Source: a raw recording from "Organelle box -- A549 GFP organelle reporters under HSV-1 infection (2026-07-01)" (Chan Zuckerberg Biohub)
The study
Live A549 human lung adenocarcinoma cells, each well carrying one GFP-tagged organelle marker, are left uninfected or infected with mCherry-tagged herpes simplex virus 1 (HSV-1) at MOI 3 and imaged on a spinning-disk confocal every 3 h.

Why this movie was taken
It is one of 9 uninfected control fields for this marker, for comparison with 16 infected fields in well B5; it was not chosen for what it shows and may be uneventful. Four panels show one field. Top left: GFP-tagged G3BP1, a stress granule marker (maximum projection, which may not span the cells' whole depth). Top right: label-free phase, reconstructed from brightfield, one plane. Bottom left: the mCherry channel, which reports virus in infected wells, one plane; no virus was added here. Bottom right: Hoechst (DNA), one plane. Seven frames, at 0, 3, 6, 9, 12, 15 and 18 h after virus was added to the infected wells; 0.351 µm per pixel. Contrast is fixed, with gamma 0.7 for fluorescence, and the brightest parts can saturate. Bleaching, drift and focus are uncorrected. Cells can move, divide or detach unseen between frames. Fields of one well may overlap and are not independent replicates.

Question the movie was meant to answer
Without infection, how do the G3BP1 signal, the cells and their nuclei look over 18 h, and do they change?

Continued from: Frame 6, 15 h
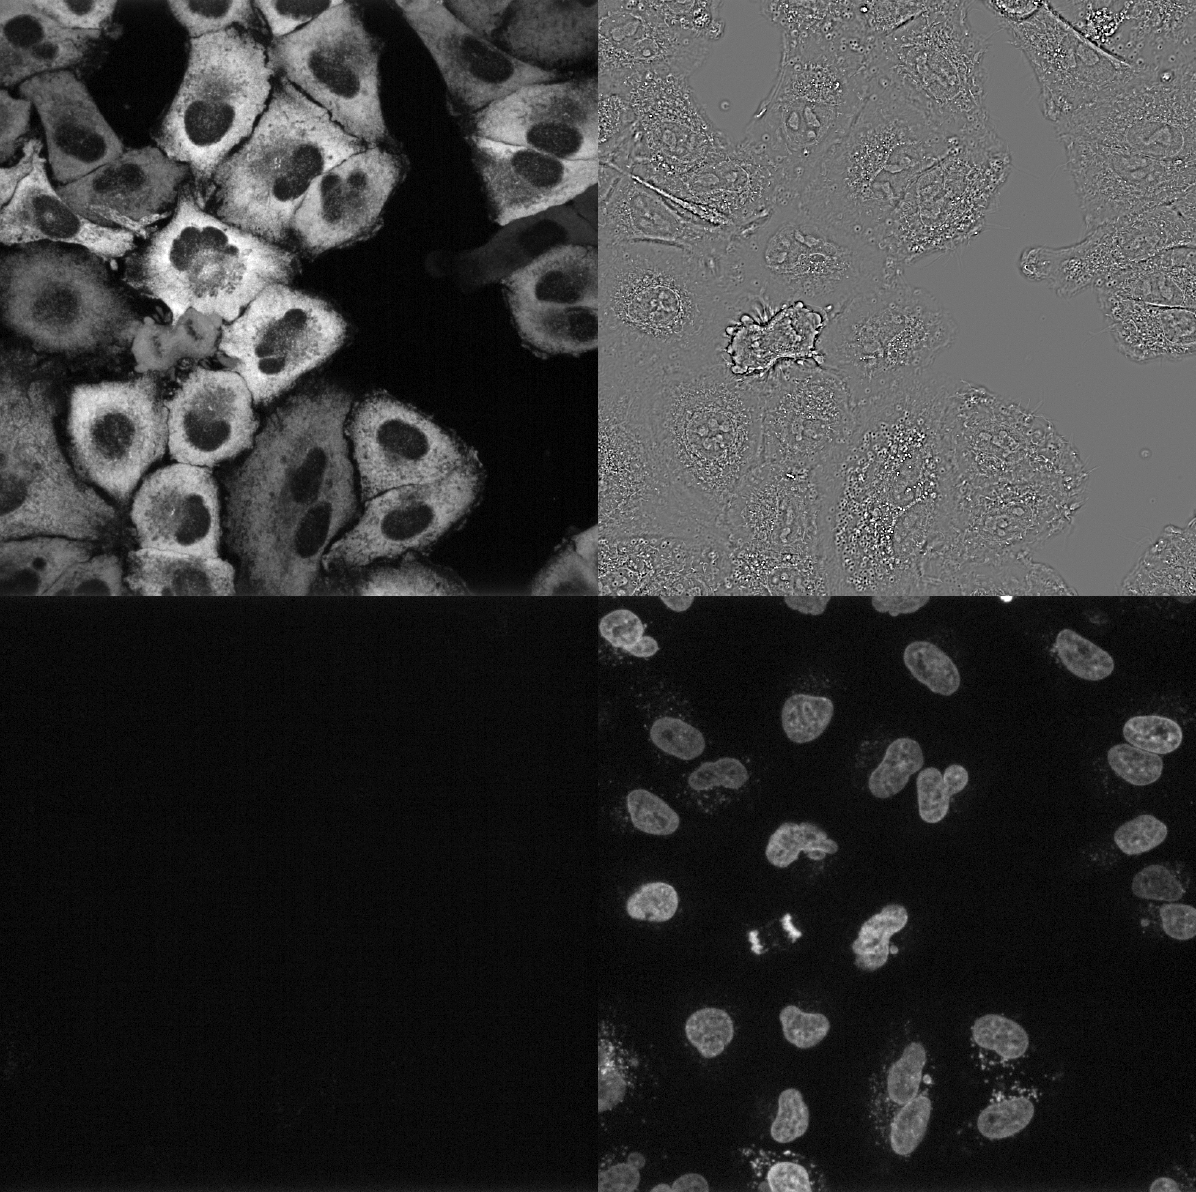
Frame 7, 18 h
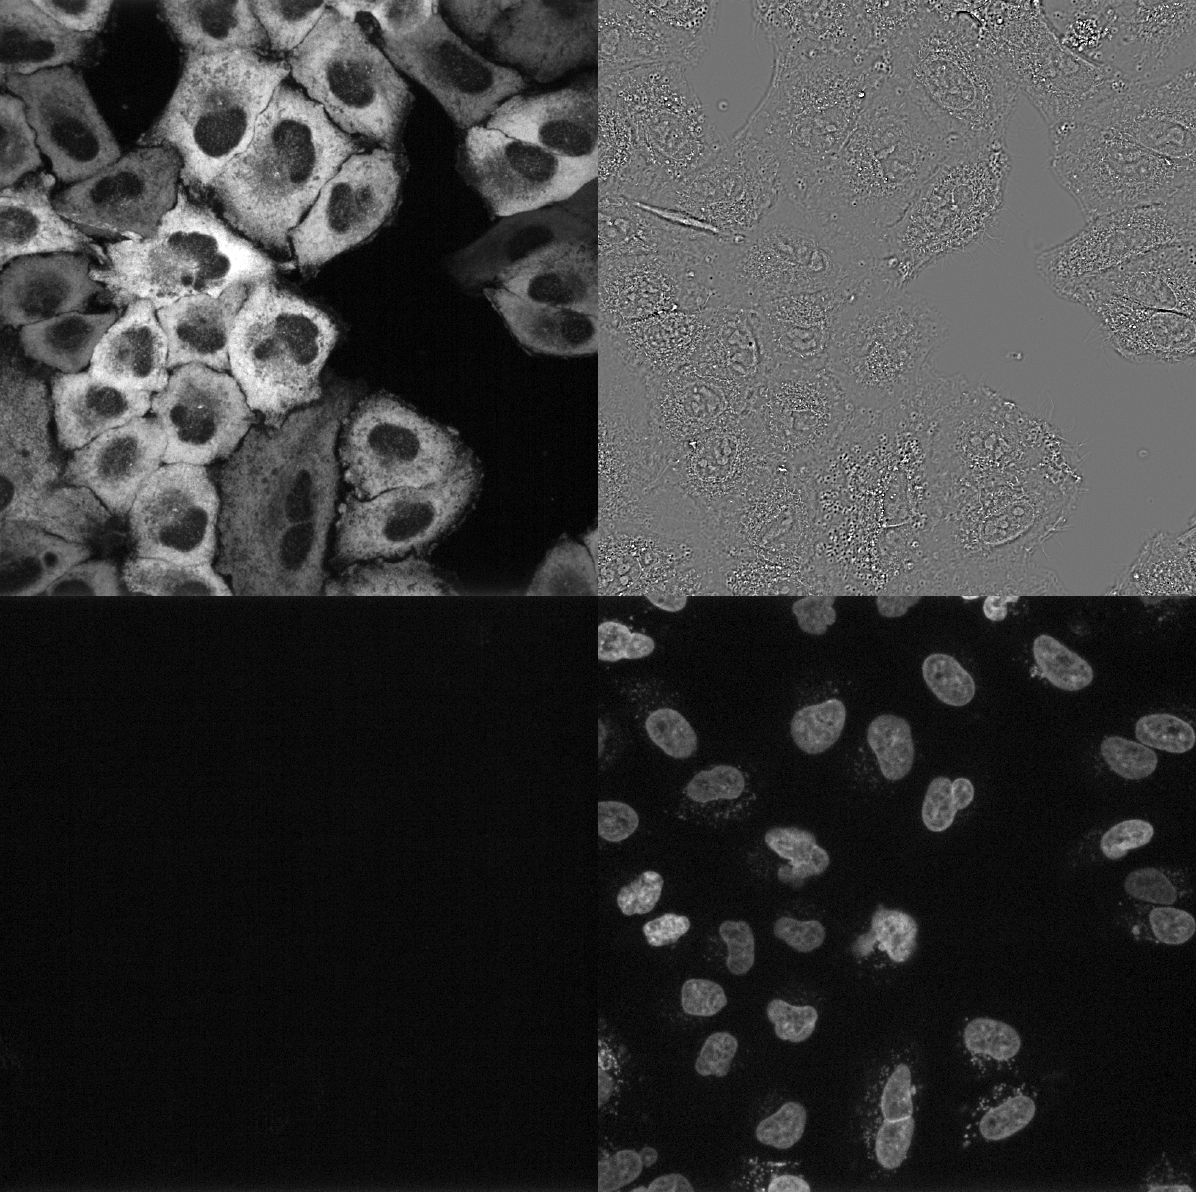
Three cells have completed, or almost certainly completed, division in this interval, so the uninfected population is still cycling at 18 h. The central anaphase cell is replaced by two spread daughters with indented interphase nuclei that exclude G3BP1. Their cytoplasmic signal is back near their neighbours' level, so its dip in mitosis probably reflected rounding and mixing with nuclear volume rather than protein loss. The G3BP1-poor cell to the left and a lower-island cell have each given way to two smaller cells. The left pair's small, bright, coarsely textured nuclei suggest the more recent exit, with chromatin still decondensing.

The daughters pack against their neighbours and fill the gap left by rounding. Both fragmented-nucleus cells survive, and the lower one's lobes now curve around a G3BP1-containing zone. The right-hand crawler's blunt protrusion has broadened into a flatter edge.

Over 18 h, G3BP1 stays diffuse and cytoplasmic through growth, crawling and division, with sparse juxtanuclear spots but no widespread stress granules in any sampled frame. mCherry remains nearly empty.

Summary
In unstressed cells, G3BP1 stays dispersed in the cytoplasm; when translation initiation stalls, it binds the released mRNA and condenses into stress granules. Here it remained diffuse and largely outside interphase nuclei from 0 to 18 h, with only sparse, mostly juxtanuclear spots. Meanwhile the A549 cells crawled, sealed gaps and proliferated, their cover rising from about half to three quarters of the field. An upper-island cell was in probable prophase at 6 h, with G3BP1 still excluded from its nucleus, and two daughters occupied its place by 9 h. A lower-island cell, rounded around a chromosome plate at 9 h, was replaced by two spread cells by 12 h. A central cell reached late anaphase or early telophase at 15 h and gave daughters by 18 h, when two other cells had almost certainly divided too. In rounded mitotic cells, G3BP1 filled the space around the chromosomes, then was excluded again from the daughter nuclei. Two cells with fragmented nuclei, joined at 0 h by what looks like a chromatin bridge, survived throughout.

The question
Without infection, G3BP1 organisation barely changes: no sampled frame shows widespread stress granules, and the main redistribution is the temporary mixing during mitosis (9 and 15 h). Its median level over cell-covered area falls only about 13%, with similar falls in two other uninfected fields; bleaching, spreading and new cells could all contribute. An infected field with the same marker does show cells with clustered G3BP1 granules from 9 h, so granules would have been visible here. Cells and nuclei do change, through crowding, shape remodelling and division (6, 9, 15 and 18 h). No death was seen; the clumped nucleus at 0 h was followed by a spread cell with a smooth nucleus. The mCherry channel stays nearly empty throughout. The movie answers the question clearly for this field, but only partly in general: transient granules or deaths between 3 h samples would be missed, and one field cannot represent the well.

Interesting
1. Two cells with fragmented nuclei stay spread for 18 h; their nuclei roughly double in area, and the lobes curve around G3BP1-containing zones by 15–18 h. The DNA strand between them at 0 h makes a shared faulty mitosis likely; shaping by the centrosome or Golgi is a guess. Lobing alone is no such sign: the central cell's cleft nucleus smoothed by 6 h and divided normally. Lamin, pericentrin and Golgi labels with 10-min imaging would test this.

2. The large lower binucleate cell persists without visible division while neighbours divide. It could be arrested after failed cytokinesis or simply cycling slowly; confidence in arrest is low, because in another field of this well a similar binucleate cell rounded up, appeared to split into three, and was one multinucleate cell 3 h later. FUCCI, EdU and p21 staining over several days would separate these.

3. Neighbours differ in G3BP1 level, and the dim left cell at 15 h gives two dim cells at 18 h. Expression may be heritable, which could alter the granule threshold; I am moderately sure of the inheritance and unsure of the consequence. Lineage tracking followed by arsenite would test both.

